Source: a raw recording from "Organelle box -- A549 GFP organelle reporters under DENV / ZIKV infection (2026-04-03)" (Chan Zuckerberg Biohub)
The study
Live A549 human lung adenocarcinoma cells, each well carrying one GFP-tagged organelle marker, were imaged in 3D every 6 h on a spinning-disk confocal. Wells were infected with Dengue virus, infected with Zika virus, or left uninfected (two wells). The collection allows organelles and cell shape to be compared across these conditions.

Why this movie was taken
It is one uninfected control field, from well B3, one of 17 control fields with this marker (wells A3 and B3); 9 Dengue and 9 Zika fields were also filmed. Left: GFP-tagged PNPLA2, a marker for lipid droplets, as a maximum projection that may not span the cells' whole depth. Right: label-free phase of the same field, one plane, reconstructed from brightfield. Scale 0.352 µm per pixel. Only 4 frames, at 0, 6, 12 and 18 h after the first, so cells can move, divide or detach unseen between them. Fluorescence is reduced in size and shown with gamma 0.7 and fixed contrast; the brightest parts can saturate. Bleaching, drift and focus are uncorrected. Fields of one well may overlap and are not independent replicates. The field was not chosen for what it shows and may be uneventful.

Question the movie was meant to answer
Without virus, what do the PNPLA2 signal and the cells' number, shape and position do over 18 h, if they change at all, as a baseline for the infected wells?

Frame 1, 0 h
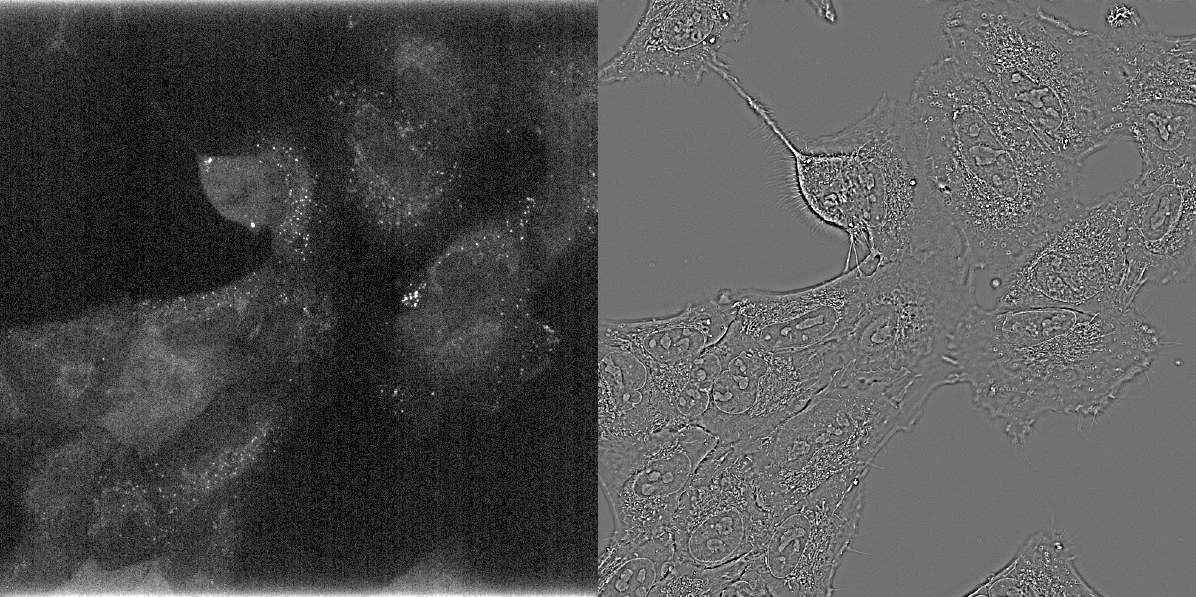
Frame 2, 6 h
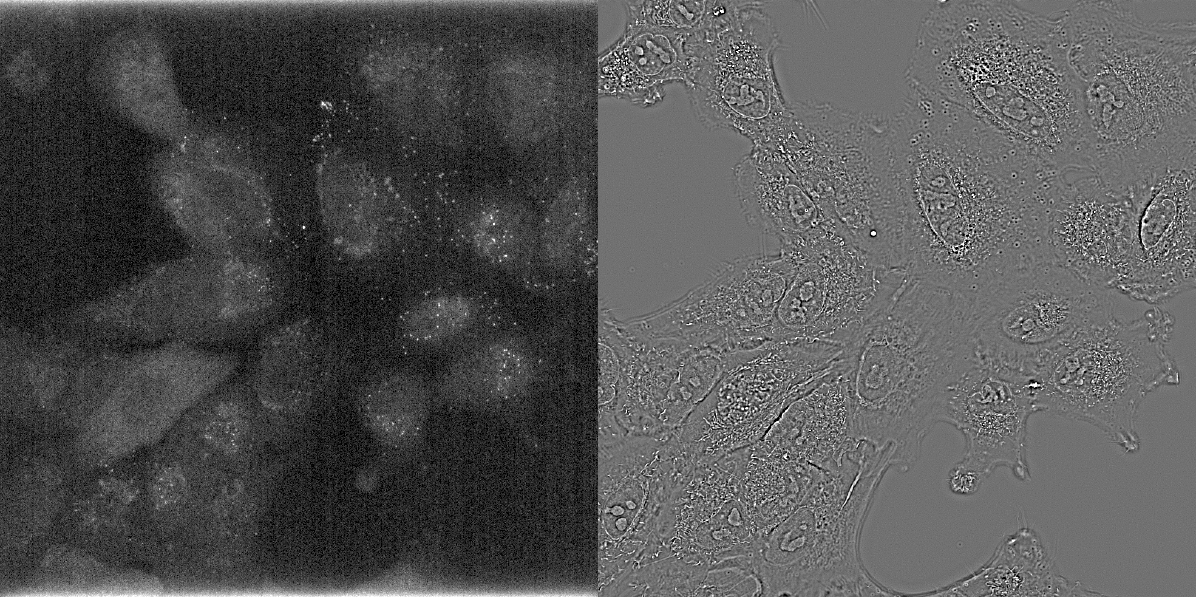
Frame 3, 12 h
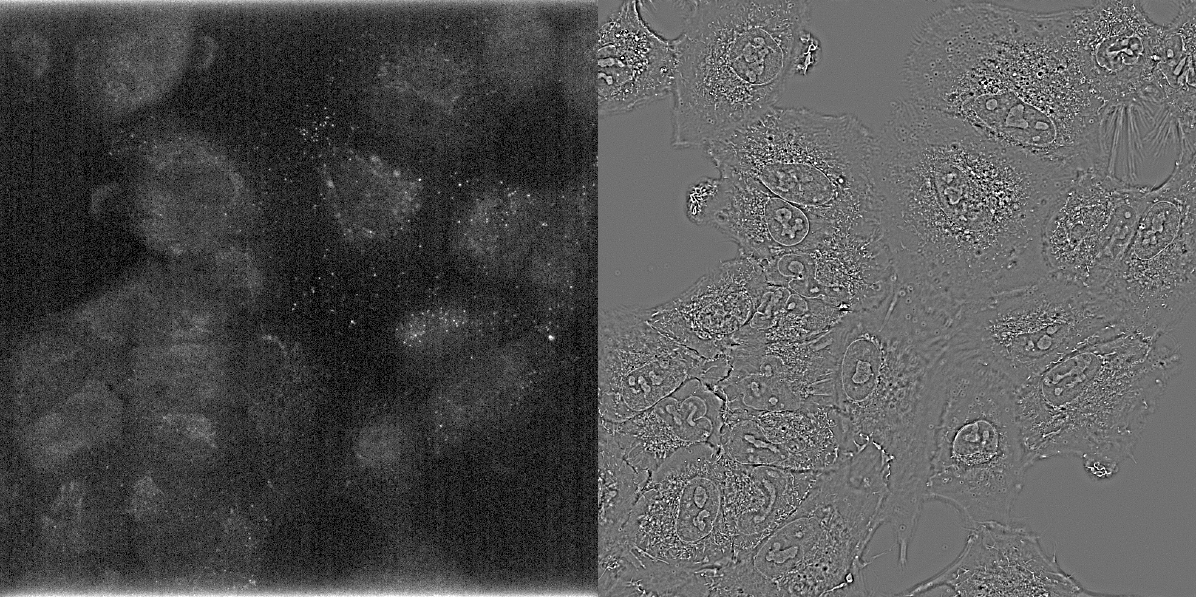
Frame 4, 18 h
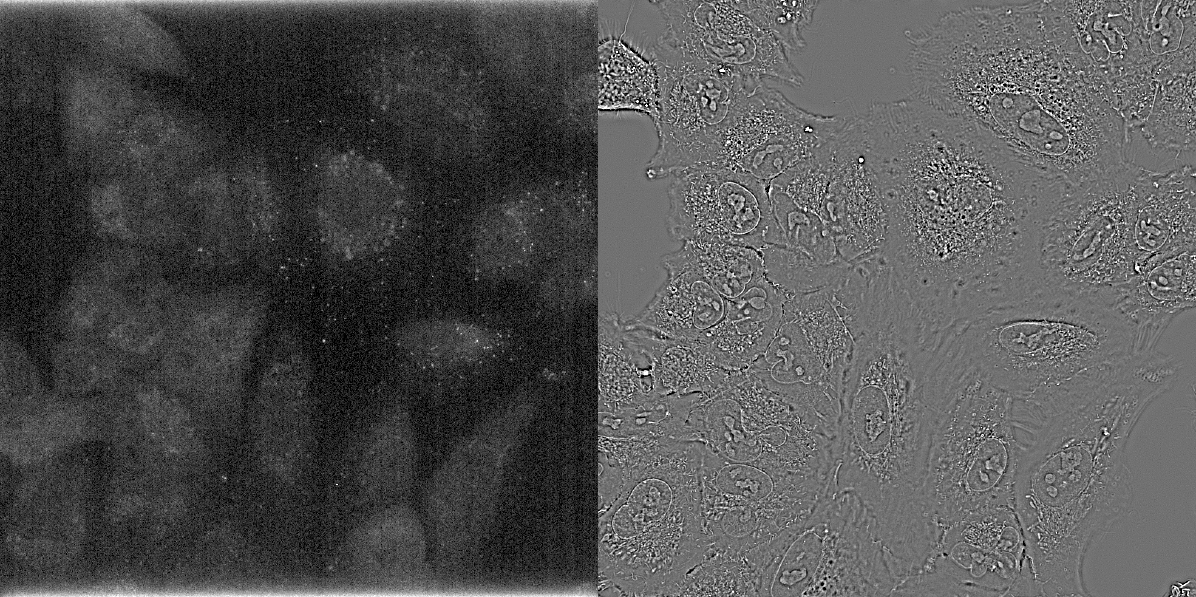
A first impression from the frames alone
PNPLA2 foci recur at cell vertices and tips, including both corners of the taut edge. Seen: at 0 h the two brightest PNPLA2 foci of the tethered cell sit at the two ends of its concave edge, one at the tether base and one at the lower fibre-bearing corner. Its body otherwise has almost no puncta. The broad right-hand cell has a tight cluster at one end and puncta at its opposite tip, and at 18 h a few puncta lie by the spindle cell's tail end. Inference: lipase-bearing droplets may be swept into corners as cytoplasm retracts, carried there on microtubules, or kept near sites of adhesion and membrane turnover. The earlier notes mention single edge clusters but not this shared position. Thin margins also show puncta more clearly, so chance and visibility must be excluded.

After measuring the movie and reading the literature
Bright lipase spots show no overall corner preference
Bright spots of a lipid-droplet enzyme do sit at both corners of one stretched cell, but only 14 of 60 free cell corners checked had a spot, against about 15 expected by chance, so corners hold no detectable excess overall.

The first reader saw PNPLA2-GFP foci at cell corners and proposed that lipase-bearing droplets are swept, carried or held there. The spots are real; a general corner preference is not supported. The decisive tests of cause (lipid dye, adhesion and microtubule labels, minute-scale imaging) cannot be run here, and corners between cells were not tested.

Seen. At 0 h the two strongest puncta lie at the two ends of one tethered cell's taut edge, on refractile bodies in phase, which fits lipid without proving it. Three details fail. The broad right-hand 'cell' is two cells, with cluster and opposite tip in different ones (by eye). The tethered body holds seven puncta in a hand-drawn outline. The spindle cell's tail at 18 h has none; three weak spots lie on a separate patch beyond it. That leaves one cell with two corner foci, a lamella tip and a tapered end.

Tested. Of 60 free-edge corners marked on phase in six frames of four movies, 14 had a punctum within 5 µm; 14.8 were expected at the same distance from the edge. A 1.5-fold excess would rarely look like this (probability 0.014), but a 1.25-fold one is not excluded. An automated rank of corner sharpness over six movies averaged 0.502 (CI 0.473-0.531) for 250 clusters, and 0.501 with a thickness proxy matched. Moving 10% of puncta to corners would have shown.

Against this reading. The Zika field ranks 0.649 (CI 0.504-0.792) on 8 clusters, and the unweighted mean of 22 frames is 0.541 (SEM 0.026), raised by sparse frames; 11 of 22 exceed 0.5. The main movie's rank climbs to 0.77 at 18 h on 4 clusters. uninfected2_7 at 0 h had 4 of 8 corners occupied versus 1.0 expected (P=0.012, uncorrected); at 12 h, 1 of 6. The automated test misses the tethered corners, because tether and fibres fill the outline, and I marked corners knowing the claim.

Artefact. Maximum projection can stack spots from other heights onto corners, and gamma with saturation blurs brightness ranks. Two control fields share cells. Tracking across 6 h failed.

Explanation (inference, about 80%): spread droplets, with striking cases selected by eye. Trapping in one contracting cell is an anecdote. The record says nothing of it. Nearest print is droplet dispersion to the periphery on microtubules (PMC4446796); nothing new is established.

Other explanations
1. Effect confined to contracted, tethered cells: retraction packs droplets into anchored corners. For: in 1 cell the two brightest puncta are at both corners, which occupy 15.8% of the outlined body and 25% of its rim. Against: chosen after seeing it; the contracted cell in uninfected1_5 had 1 of 4 corners occupied. About 10%.
2. Weak general corner targeting (below about 1.5-fold), by microtubules or adhesions. For: ZIKV_4, uninfected2_7 at 0 h and the unweighted frame mean; droplet transport on microtubules is known (PMC4446796). Against: pooled tests at chance. About 7%; no mechanism tested.
3. Debris or other non-droplet bodies. For: the lower focus is strikingly refractile and free round particles exist nearby. Against: within the outline and GFP-positive; refractility also fits lipid. No lipid dye. About 3% as the whole explanation, more for the single lower focus.
4. Noise or display as source of the spots: excluded. Projection placing out-of-plane puncta at corners: possible for single foci; made less likely for the two tethered foci by their match to bodies in one phase plane.

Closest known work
Nearest opened: PMC4446796 (passages): starvation disperses droplets from the cell centre to the periphery on detyrosinated microtubules, in Vero and other cells. Same: droplets in the periphery. Different: radial dispersion in lipid-loaded cells, no corners. What is left as new here: nothing established.
PMC13703789 (opened, passages): LAMP1 vesicles enriched at focal adhesions in HeLa; lysosomes, not droplets.
PMC13539429 (opened, passages): droplets unevenly placed in migrating Drosophila border-cell clusters, fewer at the front; ATGL affects migration; cluster scale, not corners.
PMC9368945 (opened, no match to searched words; abstract): ARP2/3, MYH9 and droplet motility in HeLa.
PMC6389287 (opened, passages): VPS13A and droplet motility.
PMC11721518 (opened, no relevant passage): ATGL lipolysis.
Searches 17-21, 28-30, 34-35 gave no report of PNPLA2 or droplets at cell corners.

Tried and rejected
A first automated test with a looser outline (mean rank 0.503, 280 clusters) was replaced because the tethered corners scored low; the tighter outline with tethers removed still scored them low, so hand-marked corners were added (whose summary crashed; totals recomputed from its table). Frame 1-2 phase registration failed (222,241 px), so foci were not tracked. Infected movies served only as extra fields; no virus comparison was made.

